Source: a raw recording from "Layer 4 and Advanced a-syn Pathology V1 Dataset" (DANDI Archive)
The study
Alpha-synuclein preformed fibrils, which seed Lewy-like aggregates, were injected into mouse primary visual cortex (V1). Neuronal calcium was then imaged there in vivo, in layer 4 at 3-6 months and in another mouse line at an advanced stage.

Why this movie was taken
It is one of many runs collected to follow V1 activity after injection. This is a live Scnn1a-Cre:GCaMP8s mouse 3 months after injection; the file does not say whether it got fibrils or was a control. The run is labelled DG, read as drifting gratings; stimulus times are not stored. Two-photon imaging; GCaMP8s, mainly in layer 4 excitatory neurons, brightens when they fire and does not label aggregates. Left: fluorescence, fixed contrast. Right: same field, dF/F against each pixel's 30th percentile in the clip, black 0% to white +48%; fine speckle is noise, embossed edges are tissue motion. The clip is 150 frames, 0-59.6 s, about 0.4 s apart, each averaging 4 raw frames (10 Hz), from raw frames 202-801 of 1500. Averaging blurs fast events. Frames were rigidly aligned (shifts up to 7 px); residual motion and bleaching are uncorrected. Scale not recorded; the view may be rotated or mirrored. Not chosen for its content; may be uneventful.

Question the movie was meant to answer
Which cells, if any, change in fluorescence during the run, when, how strongly, and are changes shared across the field?

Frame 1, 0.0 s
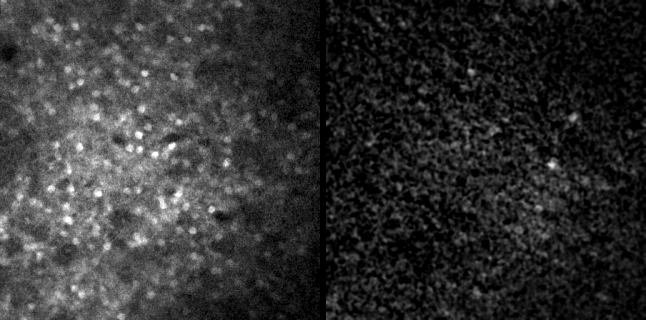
Layer 4 excitatory neurons of mouse V1 fill this field as densely packed small somata in a hazy neuropil of dendrites and axons, with dark unlabelled gaps that are probably blood vessels cut by the focal plane. In V1 generally, these cells receive thalamic input, excite one another, are restrained by local inhibition, and pass visual signals mainly to the superficial layers. When a neuron spikes, calcium enters through voltage-gated channels and GCaMP8s brightens, then dims as calcium is buffered and pumped out. Drifting gratings should recruit cells tuned to each orientation, and the study asks whether seeded alpha-synuclein pathology alters that activity; this animal's treatment is unknown, and aggregates are invisible here.

At the start the population is mostly quiet. Many somata are bright in raw fluorescence yet stay dark in dF/F, so their brightness probably reflects indicator level or steady calcium rather than current firing. Only about three separated, soma-sized spots stand clearly above baseline, the strongest at the edge of the dimmer part of the field, suggesting sparse firing in individual cells. A faint, diffuse lift near that cell could be neuropil activity or slow baseline drift. Nothing field-wide is evident, and one frame cannot link these cells to a grating.

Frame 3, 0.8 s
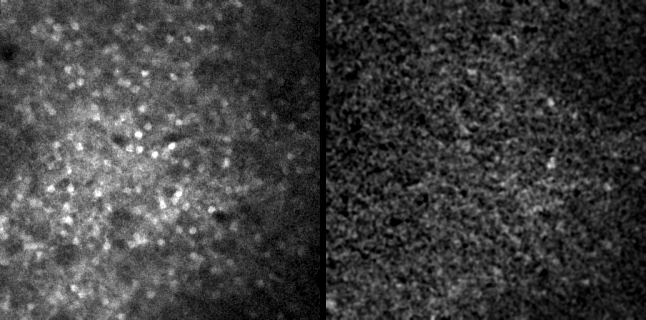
Activity in the layer 4 population is turning over cell by cell rather than recruiting a large group together. The strongest neuron from the start stays above baseline, while the cell above it, toward the dimmer flank, fades over 0.8 s. A different soma nearby is faint at 0.4 s and clearer by 0.8 s. A fourth, higher in the field, stays lit but weakens against its surroundings. The fading cells are probably clearing calcium after spikes that ended earlier, while the newcomer and the sustained cell probably fired during the interval; averaging hides individual spikes.

Beneath these cells, a weak dF/F lift spreads from the initial patch to much of the field, taking mean fluorescence from about 5% to 10% above baseline. Shared dendritic and axonal activity in the neuropil could do this, for instance from common visual or arousal-related drive. The tissue hardly shifts sideways meanwhile, so lateral motion is an unlikely cause, though a focus or brightness change is not excluded. It is too small and brief to call a population response yet.

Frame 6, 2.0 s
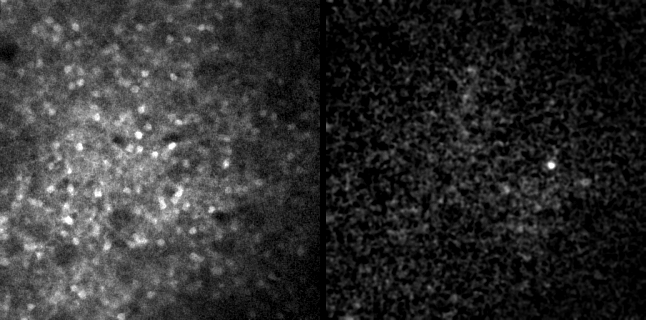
One layer 4 neuron is now firing apart from its neighbours. The soma at the edge of the dimmer flank, active since the start, gains on its surroundings at each step from 0.8 s and by 2.0 s reaches the top of the scale, near +48% dF/F or more, with its raw fluorescence brightening too. A rise over more than a second probably means repeated spikes whose calcium arrives faster than it can be cleared. The active cell higher in the field has faded to barely detectable by 1.2-1.6 s, so the two do not share a time course. A few other soma-sized spots are only marginal.

The diffuse lift drops by 1.2 s, vanishes at 1.6 s and partly returns at 2.0 s, while this neuron keeps its gain. Its signal therefore isn't a by-product of the background. Shared neuropil input could fluctuate this way, but so could small focus shifts or brightness changes, so the lift still doesn't establish a population response. Selective visual drive to this cell is possible, but stimulus timing is unknown.

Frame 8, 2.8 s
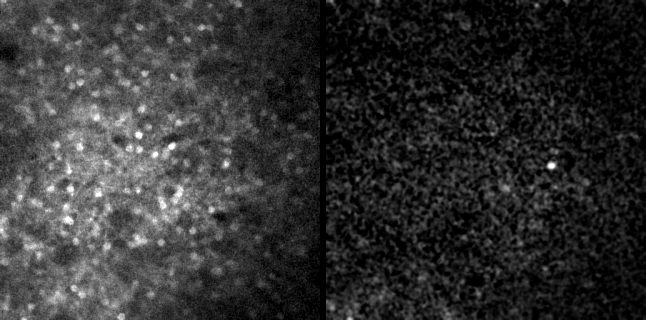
The same layer 4 neuron stays strongly active while its neighbours remain near baseline. Its soma holds at or near the top of the dF/F scale at 2.0, 2.4 and 2.8 s; its raw fluorescence, which that ceiling does not limit, is about 50, 63 and 48% above baseline, so calcium fluctuates around a high plateau rather than climbing steadily. In mouse V1, GCaMP8s usually falls by half in well under a second once a grating ends (PMC10060165), so the cell is probably still spiking, although slow clearance after an intense burst could prolong the signal. A fainter soma-sized spot nearby, present at 2.0 and 2.8 s but unclear at 2.4 s, is not convincingly active.

The diffuse lift broadens across much of the field at 2.4 s and partly subsides by 2.8 s, without a matching group of somata lighting up. Shared subthreshold input wouldn't necessarily raise calcium much; brief neuropil activity could, but so could a focus or brightness shift. So far, the only clear sustained response is one cell's, not the population's.

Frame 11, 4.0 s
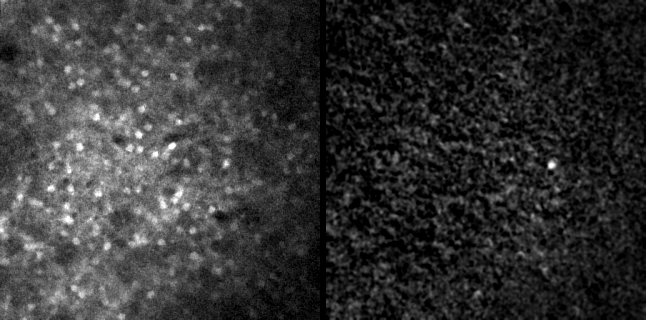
A few layer 4 neurons join the sustained cell, but only briefly and weakly. At 3.2 s, a soma in the central field lights up after barely showing at 2.8 s. It is faint by 3.6 s and lost in the background by 4.0 s. Another, low in the field, appears at the same time but fades more gradually and is still just visible at 4.0 s. Both look like short bursts followed by calcium clearance, with the difference probably reflecting spike number or timing.

The diffuse lift also peaks at 3.2 s and largely collapses by 3.6 s. Its coincidence with new somatic signals makes a shared input somewhat more plausible, but a focus or brightness shift could cause the lift and exaggerate those signals.

The neuron at the dimmer flank stays strongly elevated throughout, now for about 2 s since reaching the top of the scale. It looks slightly weaker at 4.0 s, perhaps the start of clearance, though streaked texture across the field suggests motion there too.

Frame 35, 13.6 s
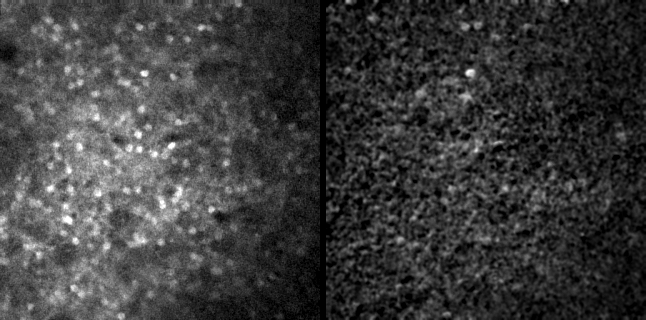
The layer 4 population goes through two shared active phases, the second its broadest so far, with sparse firing between them. The flank neuron first clears its calcium, falling from about 45% above baseline at 4.0 s to 16% at 5.6 s. Mean fluorescence then rises to about 17% at 7.2 s and stays raised to 8.8 s, while a central soma and another low in the field fire and clear again by 9.6 s. At 9.6-10.4 s the field is quieter, apart from an upper neuron and one lower down.

The lift returns by 11.2 s and reaches about 22% at 11.6 s, when several separate somata light up together, including one near the upper border. They keep their own timing. A different central neuron is strong at 11.6-12.0 s and fades by 12.8 s; the upper neuron is strong at 12.0-12.8 s, dips at 13.2 s and still stands out at 13.6 s, after most of the lift has gone. Common visual or arousal-related drive probably raised neuropil calcium while only some cells fired strongly. Lifts near 4.8, 8 and 12 s are roughly 4 s apart, as repeated stimuli would pace them, but no grating time is available and a brightness or focus change could still contribute.

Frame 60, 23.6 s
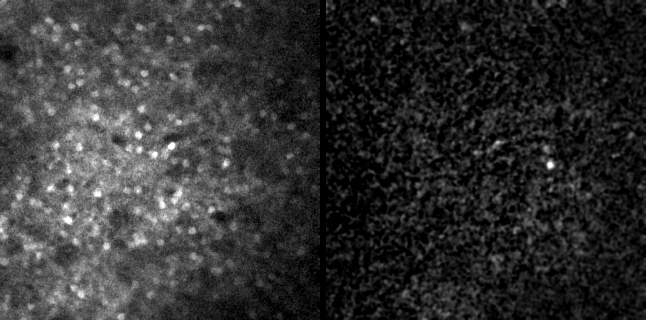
The layer 4 population passes activity from cell to cell through two more shared phases, then falls quiet around one persistent neuron. A soma just below the earlier upper neuron is active from 13.6 to 16.4 s; the upper neuron fires again from 16.4 s, peaks at 17.6 s and clears. The shared lift reaches about 21% at 16.4 s, nearly matching 11.6 s, and returns to 12-15% at 19.2-20.0 s with several somata lit. The tissue jolts and smears at 18.8-19.2 s, probably as the animal moved, so part of that second rise may be motion or movement-related arousal.

A neuron far into the dimmer flank comes on at 16.4 s, peaks at 18.8 s and weakens over about 2 s after 21.2 s, probably through repeated spiking and then clearance. The earlier sustained flank neuron rises sharply at 19.2 s, reaches about 61% at 20.0 s, dips to 33% by 21.2 s and rebounds to 58% at 22.0 s, remaining bright to 23.6 s. That rebound against a falling background probably means renewed spiking, from selective visual input or intrinsic burstiness. Lifts at 16.4 and 20.0 s continue the roughly 4 s spacing, making recurring shared drive more plausible. A thin bright rim beside a central vessel is probably tissue motion.

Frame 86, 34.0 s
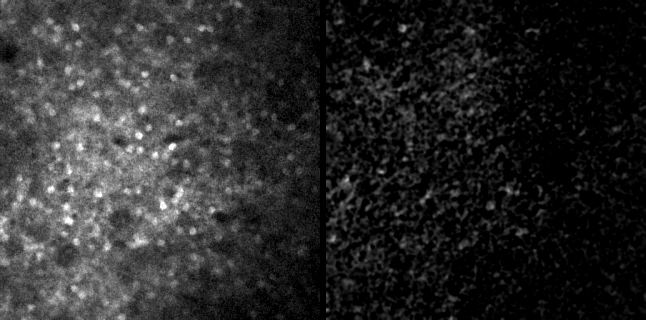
The layer 4 population passes through three weak shared rises and falls, but few neurons fire visibly with them. The flank neuron finally clears, from about 37% at 24.8 s to 20% at 25.6 s, with a brief partial return at 26.8 s before reaching baseline by about 28 s. The field dips near or below baseline at 25.6, 30.0 and 33.6 s. At 31.6 s two separate somata stand out, one in the upper field and one at the dimmer flank; the flank one began at 31.2 s, is fading by 32.0 s and sits just above the earlier sustained neuron, as a distinct neighbour.

The diffuse lift crests at about 10% at 24.8, 28.8 and 32.4 s. The last crest is nearly equal in bright tissue and dim flank and outlasts both somata. The regular spacing of about 4 s favours a paced shared input over random focus drift. Neuropil in V1 can behave this way: in layer 2/3 its grating responses are more reliable than those of nearby somata, and its fluctuations are coherent over at least 200 µm (PMC5519560). A brightness change with the same rhythm isn't excluded. By 34.0 s a weak lift returns mainly in the brighter tissue, with a few marginal somata.

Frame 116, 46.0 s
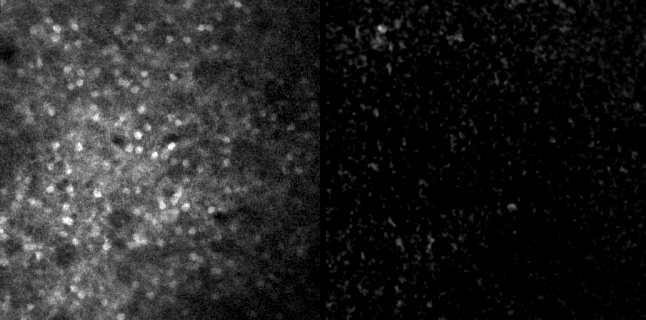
The layer 4 population recruits several neurons again, led by one central soma that stays active for about 3 s. At 35.6 s an upper-field soma, the central soma active at 7-9 s and a few others light up with a lift of about 11%. Tissue motion embosses the field then, so the fainter spots are uncertain, but the first two stay lit for about a second. The central soma clears, rises again at 38.0 s, reaches about 44% at 38.8 s and holds near 40% to 40.4 s, probably through repeated spiking, before clearing by 41.6 s. The lift swells to about 11% at 40.0-40.4 s. A soma at the field's margin fires at 40.0 s and clears over about 2 s, while two neighbours at the dimmer flank flash and fade within about a second.

Firing then becomes sparse. A soma at the upper border comes on at 42.8 s and weakens by 44.4 s; an upper-field neuron shows only around 44.0 s. A lift of about 6% at 44.8 s spreads almost evenly and is gone by 45.2 s with few somata joining. It keeps the roughly 4 s spacing, so paced neuropil drive fits it, though a brightness change could look the same. At 46.0 s one upper-field soma rises alone and has probably just spiked; a small crescent lower down could be partly motion.

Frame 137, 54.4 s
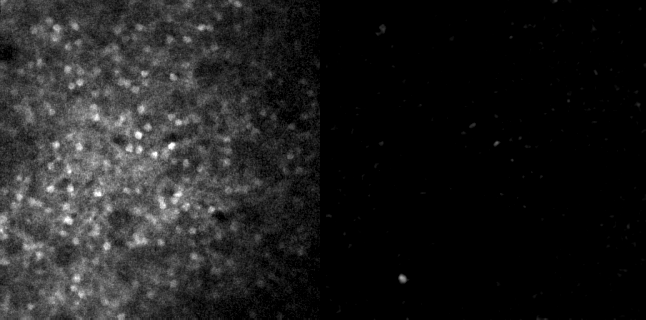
One layer 4 neuron low in the field enters a prolonged active state while its neighbours fire only briefly or not at all. Its soma is at baseline until 46.4 s, bursts to about 33% at 47.2 s, partly clears by 48.0-48.4 s, then builds to about 50% at 51.2-53.2 s and is still about 45% at 54.0 s, brighter in raw fluorescence too. The episode lasts more than 7 s, long beyond GCaMP8s decay after a single burst, so the cell is probably spiking repeatedly, from selective visual drive or its own burstiness. Such persistence alone doesn't indicate pathology.

Two somata near the dimmer flank behave differently: both rise together at 51.6 s, remain strong at 52.0 s, weaken by 52.4 s and are lost by 53.6 s, fitting short, nearly synchronous bursts followed by calcium clearance. They coincide with a shared lift of about 5% at 51.6 s, so common input is plausible for them.

By 53.6 s the field is near baseline again, and at 54.4 s it drops about 10% below, as it did at 50.4 s. The sustained cell dims at that step by more than its surroundings, so a field-wide drop contributes alongside real calcium clearance.

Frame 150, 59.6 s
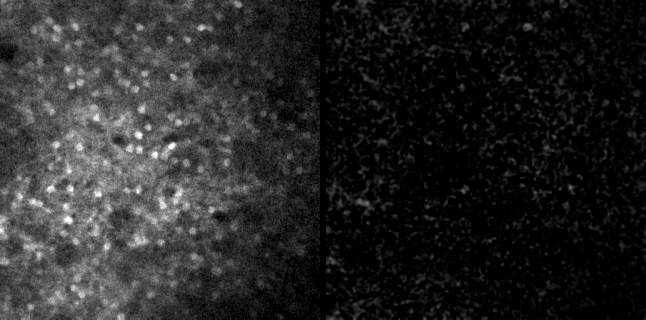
The low-field neuron's prolonged active state ends, and the layer 4 population finishes the clip without broad somatic firing. That cell is about 28% above baseline at 55.2 s, half its earlier peak, near 12% at 56.0 s, briefly up again over a raised background at 56.8 s and almost at baseline by 58.0 s. Such a decline probably reflects tapering spiking followed by calcium clearance. At 55.2 s a soma in the dimmer flank and another at the upper border are also lit; both are weaker by 56.0 s, fitting brief bursts. An upper-field soma, the one seen at 46.0 s, then rises from 56.8 s to about 33% at 57.6 s against a quiet field and fades by 58.0-58.4 s.

The diffuse lift is small now, a few percent at 56.8 s, stronger in the lower field, and less at 54.8 and 58.8-59.2 s, with a field-wide drop of about 10% below baseline at 58.0 s. The uneven spread at 56.8 s suggests regional neuropil activity or uneven focus rather than uniform brightness alone. Few somata join.

Across the clip, sparse firing with cell-specific timing is the clearest activity, over a shared background that rises and falls about every 4 s. Gratings could pace that rhythm, but without stimulus times neither tuning nor a pathology effect can be inferred.

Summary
Layer 4 excitatory neurons receive thalamic and recurrent excitation, limited by local inhibition. Spiking admits calcium, GCaMP8s brightens, and the signal fades as calcium is cleared. Here a dense population fired sparsely, with cell-specific timing. A neuron at the dimmer flank rose to the top of the scale by 2.0 s and stayed high to about 4 s, clearing by 5.6 s; the same soma fired strongly again from 19.2 to about 25 s. An upper neuron, lit at 0.0 s, was strong from 12.0 to 13.6 s and again near 17.6 s, and one far in the flank from 16.4 to 22 s. A central soma was active near 7-8, 11-12, 36 and 38-41 s, and a low-field neuron from 46.8 to about 56 s.

Diffuse lifts, up to about 22% of mean fluorescence, recurred beneath these cells about every 4 s, accompanied by several active somata near 7-8, 11.6-12.8, 20, 35.6 and 40 s. Neuropil calcium probably contributed; brightness or focus changes could too. Mean fluorescence fell about 10% from the first to the last ten seconds, consistent with uncorrected bleaching, focus drift or reduced activity.

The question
The movie answers this partly. A small minority of somata clearly change, mostly for one to a few seconds, occasionally for five or more. The strongest exceed the +48% display ceiling; in raw fluorescence the flank cell reaches about 65% at 3.2 s. The upper, central, flank and low-field cells show separate time courses. Weaker changes are shared across nearly the whole field, in bright tissue and dim flank in similar proportion. They are best supported as neural where somata join, at 11.6-12.8 s and near 40 s; at 20 s tissue motion just beforehand weakens the case. Lifts at 32.4 and 44.8 s recruit few somata but keep the same rhythm. Orientation tuning and any alpha-synuclein effect cannot be assessed.

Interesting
1. The shared signal repeats every 4.0 s, and this rhythm carries about 40% of its detrended variance. The same period appears in another 3-month grating run of this mouse and in one of a second mouse, but weakly or not at all in two other grating runs, and not in the one spontaneous run compared. Gratings probably pace it. Neuropil in V1 layer 2/3 does respond to gratings more reliably than somata and fluctuates coherently over at least 200 µm (PMC5519560). The change scales with tissue brightness and does not track lateral motion, which argues against plain stray light or lateral movement; a stimulus-locked brightness or focus change remains possible. Recover stimulus times, and compare with a blank-screen run and a calcium-insensitive channel.

2. Somatic bursts do not follow the rhythm as clearly: their onsets show no reliable locking to it, and the central soma skips many lifts, from about 16 to 33 s. In other work about 90% of layer 4 neurons responded to gratings (PMC7092962), so sparse recruitment could reflect tuning, unreliable responses or limited sensitivity here. Confidence is low, and a neighbouring cell could contribute. Segment the somata, subtract neuropil and test responses by orientation over repeats.

3. The flank and low-field neurons stay active for seconds, spanning lulls in the lift. Repeated spiking is likely; slow clearance is less so, since GCaMP8s usually falls by half in well under a second after a grating (PMC10060165). Whether this is preferred drive, burstiness or altered excitability is unknown. Use the full 10 Hz data, cell-attached recordings, and compare fibril-injected with control mice.

